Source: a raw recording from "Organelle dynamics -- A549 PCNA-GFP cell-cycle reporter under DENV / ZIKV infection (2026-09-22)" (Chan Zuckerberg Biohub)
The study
A549 human lung adenocarcinoma cells, endogenously tagged with PCNA-GFP, were left uninfected or infected with dengue or Zika virus at MOI 5 (70,000 cells seeded per well) and imaged live in 3D on a combined label-free and light-sheet microscope. PCNA marks DNA replication foci and serves as a cell-cycle (S-phase) reporter.

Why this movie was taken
It is one of 28 fields of the Zika-infected well, C4, in a collection that follows organelle and cell-cycle dynamics during infection; matching fields cover uninfected (C2) and dengue (C3) wells. It was not chosen for what it shows. Left panel: PCNA-GFP in white, a projection that may not span the full cell depth, shown at gamma 0.55; the brightest parts can saturate. Right panel: label-free phase of the same field, one plane. There are 91 frames, 30 min apart, from 3 to 48 h after infection; 0.227 µm per pixel. Virus was added before filming starts. No channel reports which cells are infected. Bleaching, drift and focus are uncorrected, and fields of one well may overlap, so they are not independent replicates.

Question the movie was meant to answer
How do the PCNA signal, the cell cycle and the appearance of the cells behave over time in a culture exposed to Zika virus, for comparison with the uninfected and dengue wells?

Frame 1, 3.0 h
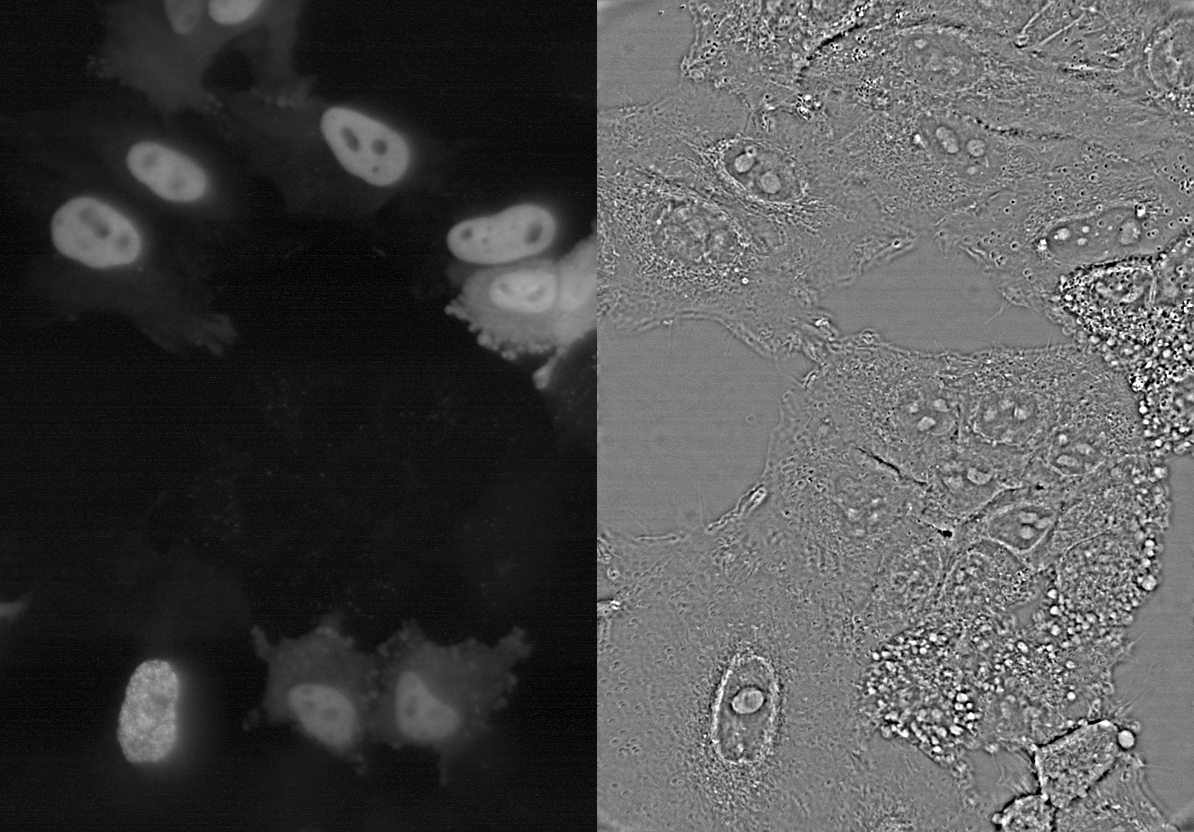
These are A549 lung epithelial cells growing as a spread, incomplete sheet. PCNA is the ring-shaped clamp that holds DNA polymerase on its template. Outside S phase it diffuses through the nucleoplasm, and during replication it gathers into foci whose pattern changes from early to late S. Zika replicates on ER membranes in the cytoplasm, so the movie tests whether exposure alters cycling, PCNA or cell structure. At 3 h, entry and early translation are probably all that infection has achieved, and nothing here identifies an infected cell.

One cell at the lower left is replicating its DNA: fine PCNA foci fill its nucleus, suggesting early to mid S. Most other bright nuclei carry smooth PCNA that spares the nucleoli, which fits G1 or G2 but cannot separate them. Two neighbouring cells near the bottom, and a pair at the right edge, also have clear cytoplasmic PCNA. The dimmer two could be recent sisters, though no division was seen.

The central cluster has intact nuclei and nucleoli in phase but almost no PCNA-GFP, so these cells probably lack the tag or express little PCNA; the reporter cannot stage them. Some cells are packed with refractile granules, perhaps lipid droplets or vesicles, already present this early.

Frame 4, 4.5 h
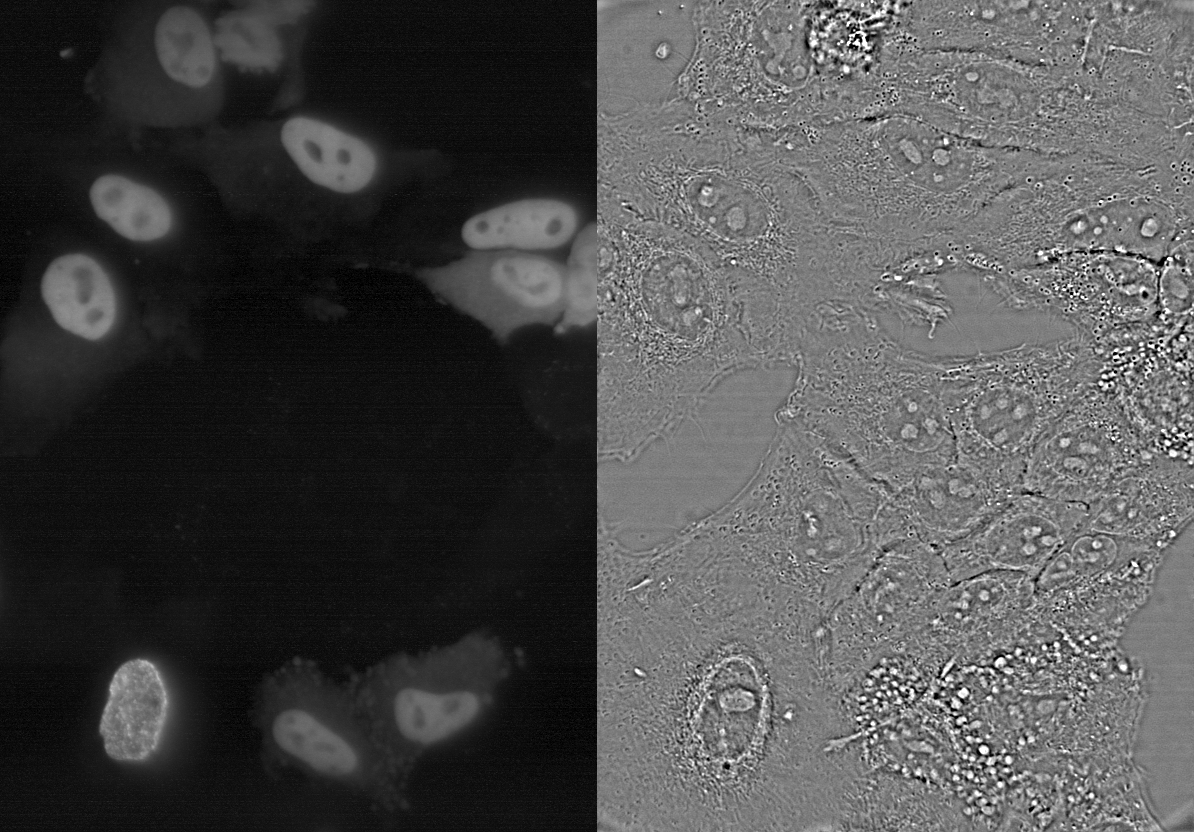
The cell at the lower left is moving through S phase. Its PCNA was spread in fine foci at 3 h and now concentrates in a rim at the nuclear edge with coarser interior clusters, which suggests replication is shifting to the later-copied heterochromatin at the lamina (mid S).

At the top, a cell has probably entered mitosis. Its bright nucleus loses its dark nucleoli by 4 h while PCNA rises in its cytoplasm, and by 4.5 h the nucleus has gone and PCNA fills a refractile, blebbed cell body at the edge of the field. Nuclear envelope breakdown would release PCNA this way, and blebbing is common as a cell leaves mitosis. Early apoptosis remains possible, since no chromosome plate or pair of daughters is visible.

Meanwhile the epithelium is spreading into its gaps, as crawling A549 cells do. The left-hand gap narrows as a cell pushes a ruffling sheet into it around 4 h. The right-edge PCNA-positive cell loses its knobby border and draws out a tapered process. The rounded-up cells at the bottom right flatten within half an hour. Because the knobs contained PCNA, some marginal spheres I called droplets or vesicles were probably blebs. Nothing ties them to Zika, and no new S-phase entry is evident.

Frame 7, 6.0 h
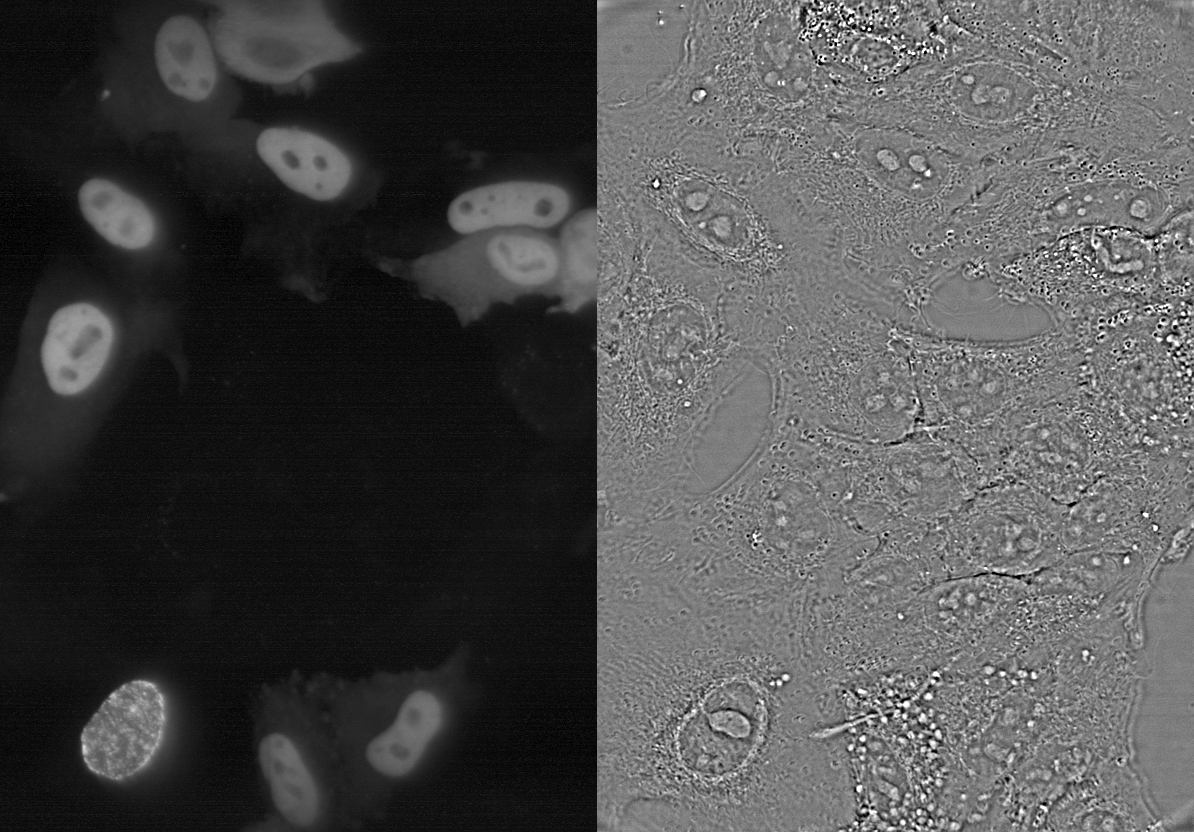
The lower-left cell is still copying its DNA and moving deeper into S phase. Its PCNA foci have become coarser and more separate, at the nuclear rim and inside, as expected when replication shifts to heterochromatin (mid, perhaps approaching late S). Its progress shows that being in the virus-exposed well has not stopped replication in this cell, whose infection status is unknown.

At the top, the refractile cell flattens as expected on mitotic exit, which makes early apoptosis unlikely. A nucleus is visible again by 5.5 h, but it holds only about two-thirds as much PCNA as the surrounding cytoplasm. The nuclear envelope has probably re-formed around chromosomes that exclude PCNA, and import has not yet caught up. A sister is not resolved and may lie beyond the edge of the field, so division itself is not proven.

The sheet keeps closing its gaps by crawling. The PCNA-positive cell on the left throws a ruffled lamella across the left-hand gap at 5.5 h, and its nucleus follows; by 6 h only a slit remains. The central gap also narrows. The remaining smooth nuclei show no new foci.

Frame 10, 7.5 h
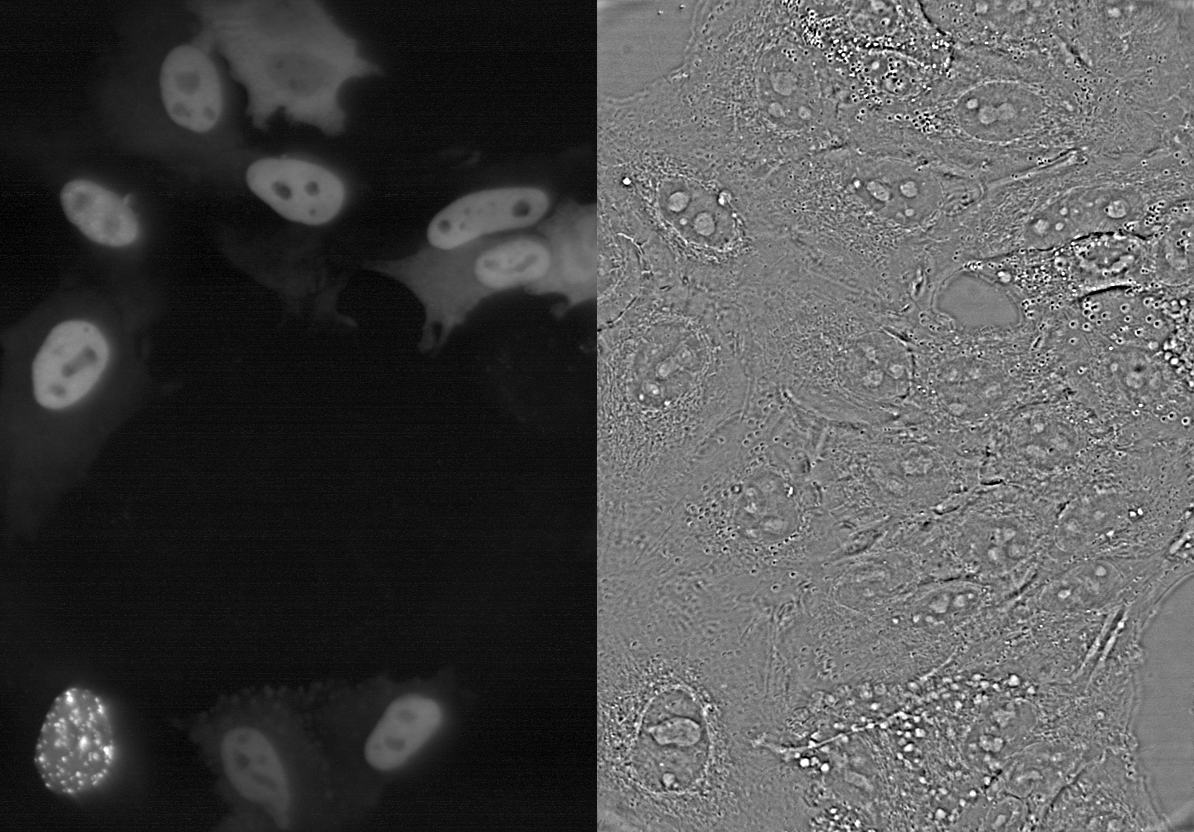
The lower-left cell has entered late S phase. Its many PCNA foci resolve into fewer, larger and brighter clusters, most abruptly between 7 and 7.5 h, at the nuclear edge and in the interior. Such clusters are known from other cells as replication forks packed into late-copied heterochromatin. The ordered early-to-late sequence has taken at least 4.5 h and argues against a replication block in this cell, whose infection status is still unknown. The other readable nuclei remain without clear S-phase foci, and no further cell enters mitosis.

The cell at the top goes on respreading after its probable mitosis, with a lobed, ruffled margin between its neighbours. Its nucleus still holds less PCNA than the cytoplasm about 3 h after the nuclear PCNA was lost, so re-import is slow in this living, motile cell.

The sheet seals the left-hand gap by 7.5 h as cells advance from its edges, while the central gap shrinks but stays open. The two bottom cells still carry PCNA-containing knobs along their shared border, consistent with persistent blebbing in cells that otherwise stay attached; nothing ties it to Zika.

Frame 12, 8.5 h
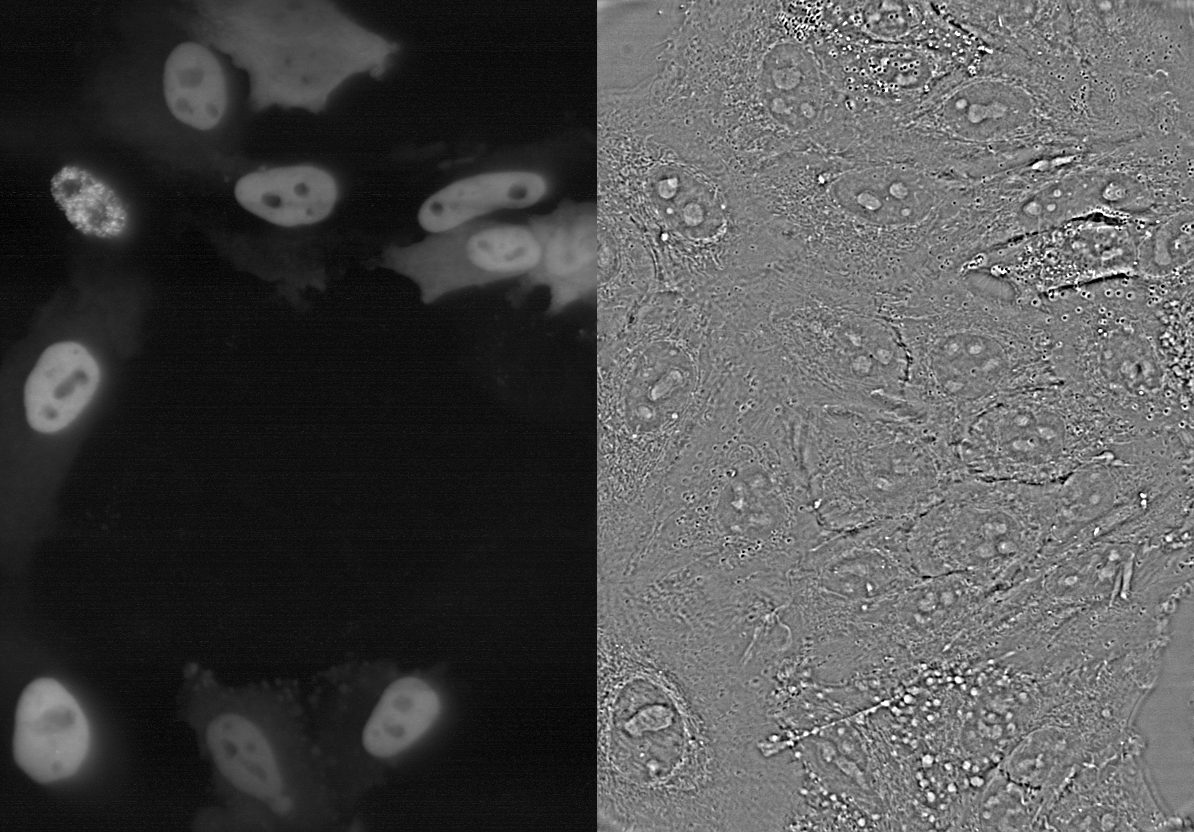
The lower-left cell has finished bulk DNA replication and entered G2. Its late-S clusters vanish between 7.5 and 8 h, and PCNA becomes smooth throughout a large, bright nucleus except the nucleolus, and stays so at 8.5 h. As the last forks finish, clamps are unloaded from DNA (by ATAD5-RFC, from other work) and rejoin the freely diffusing pool. This is the first nucleus here that its history places in G2, and mitosis should follow if nothing delays it.

Meanwhile the upper-left cell probably enters S phase. Its PCNA, only mottled at 7.5 h, breaks into many crowded foci around dark nucleoli by 8 h, and these persist. PCNA recruitment to DNA damage is a less likely alternative; ordered pattern changes would confirm replication. So one cell completes S phase as another probably begins, with no well-wide block evident, though neither cell's infection status is known.

The sheet has narrowed the central gap to a sliver beside the tapered PCNA-positive cell.

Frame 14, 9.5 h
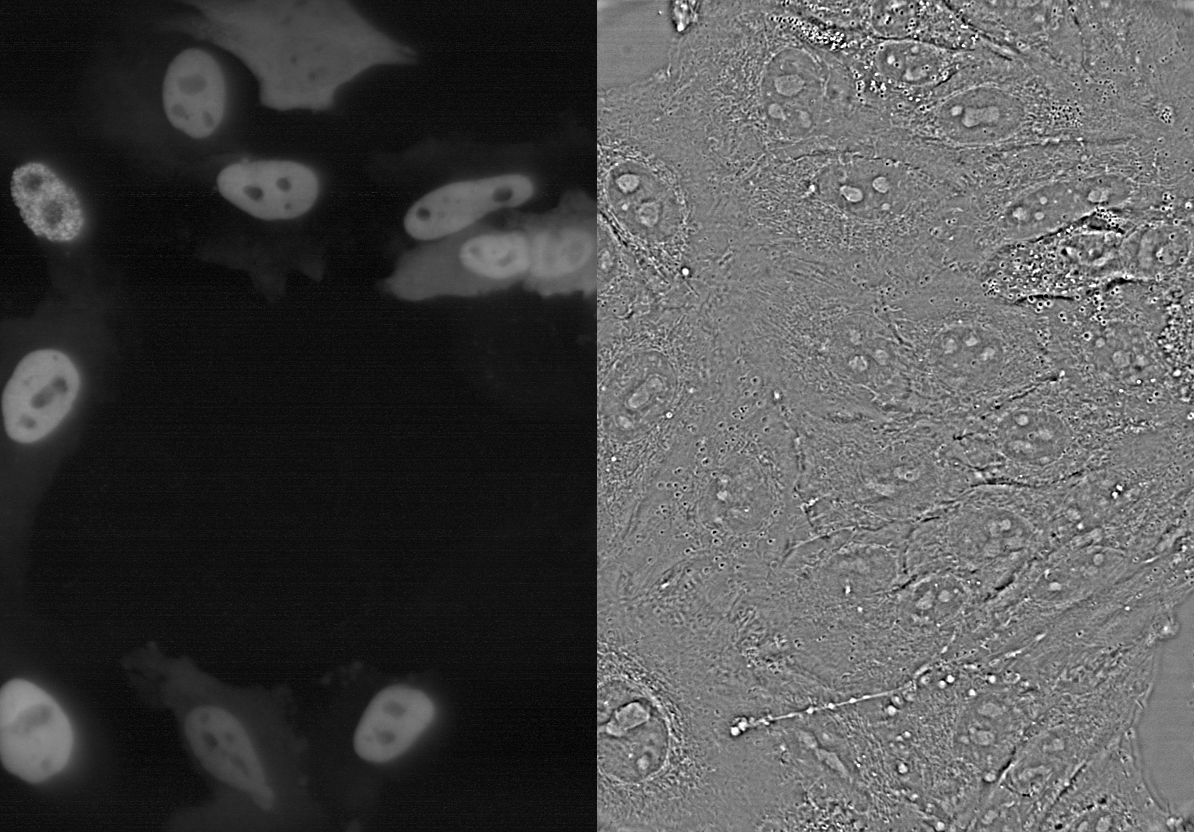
The upper-left cell is establishing replication across its genome, which strengthens the early-S reading. Its coarse, uneven PCNA foci give way to many finer foci spread through the nucleoplasm by 9.5 h, leaving only the nucleoli clear. Early S typically looks like this, with many origins firing in open, gene-rich chromatin. Damage foci remain possible, but this reorganisation makes them less likely. The lower-left G2 cell keeps smooth PCNA and shows no mitotic rounding, about 1.5 h after its foci dispersed. The other readable nuclei add no S-phase entry.

The two bottom cells are calming: the spheres and PCNA-containing knobs along their border thin out, and the left cell pushes out a broad lamella. Because both channels agree, focus alone is unlikely to explain it, so the blebbing I called persistent was probably a slowly resolving state. The sheet closes the central sliver, while the tapered right-hand cell draws in its tip. Spread and replication thus continue in the exposed well.

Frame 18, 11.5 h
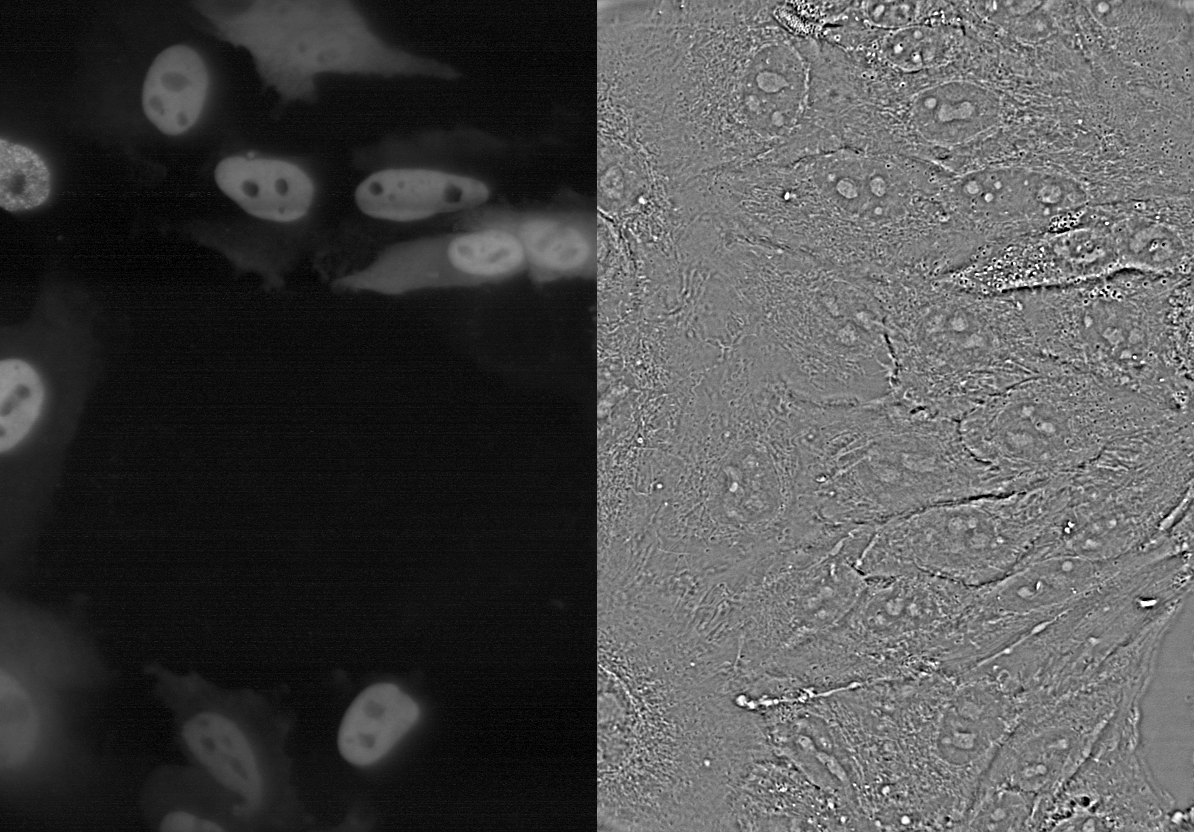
The lower-left cell probably enters mitosis, about 3.5 h after its replication foci dispersed. It keeps smooth, bright nuclear PCNA through 11 h. By 11.5 h the nuclear signal has collapsed and PCNA fills the surrounding cytoplasm, while the nucleolus and nuclear outline fade in phase. Nuclear envelope breakdown would release soluble PCNA this way, and nucleoli normally disassemble around then. Acute envelope rupture or loss of focus at the edge of the field remains possible, since neither condensed chromosomes nor clear rounding is visible; a metaphase plate or two daughters would settle it. If confirmed, this cell went from S phase through a short G2 without a block, though its infection status is unknown.

The upper-left cell stays in early S, with fine PCNA foci still crowding its nucleoplasm after more than 3 h. The other readable nuclei remain smooth.

The sheet keeps rearranging: the left-hand cells crawl toward the field edge, and the tapered right-hand cell re-extends its process, so its earlier retraction was temporary.

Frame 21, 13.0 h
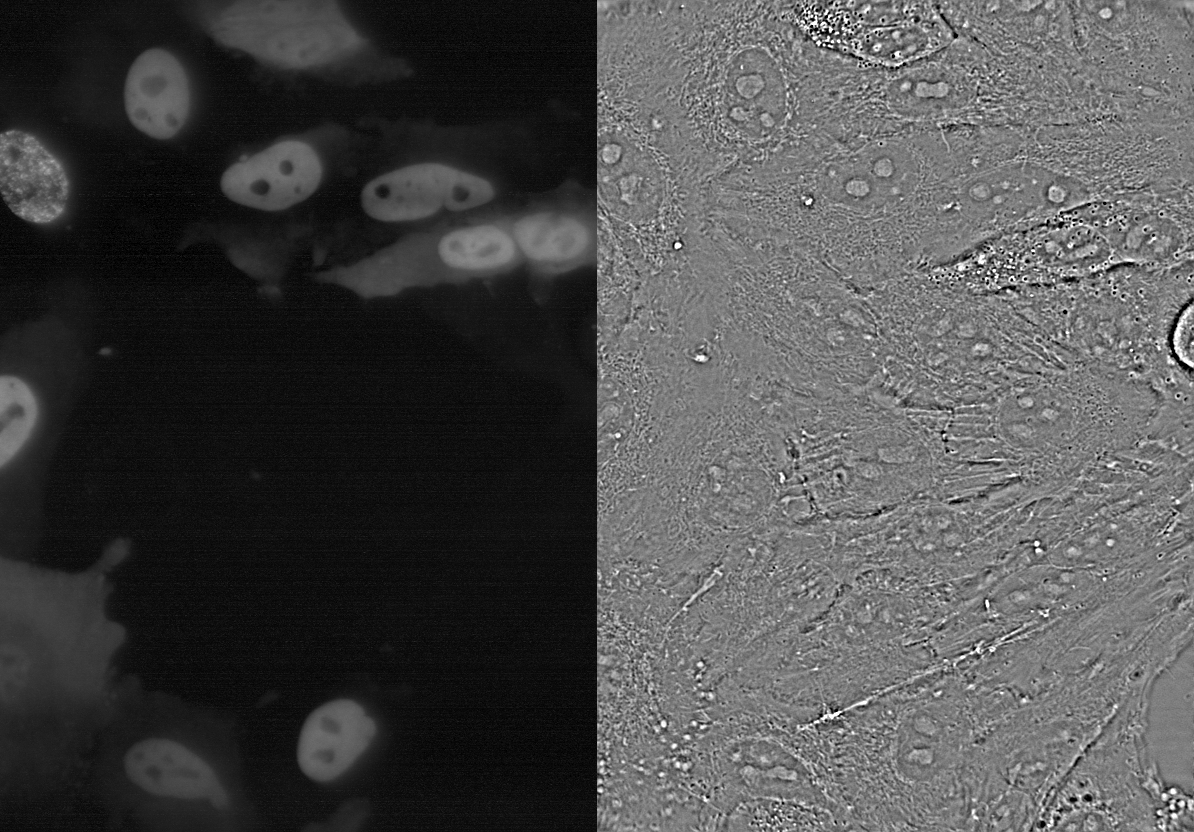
The lower-left cell has gone through mitosis, confirming the entry I inferred. By 12 h it is a tall sphere tethered by retraction fibres, with PCNA uniform throughout because no nuclear envelope confines it. By 12.5 h it has flattened again behind a blebbing, lobed margin, as cells do on mitotic exit. At 13 h a faint, mottled nuclear outline appears but PCNA is still largely cytoplasmic, so nuclear re-import probably lags. Anaphase and a second daughter are not visible, perhaps lying outside the field, so exit without division is not excluded. Its infection status remains unknown, but S phase, G2 and mitotic rounding all proceeded here.

The upper-left cell advances through S phase: its fine PCNA foci merge into coarser, brighter clusters, including some along the nuclear edge. This ordered change, about 5 h after foci appeared, favours mid-S replication over damage.

A rounded cell without evident PCNA-GFP appears at the right edge; mitosis and detachment are both possible.

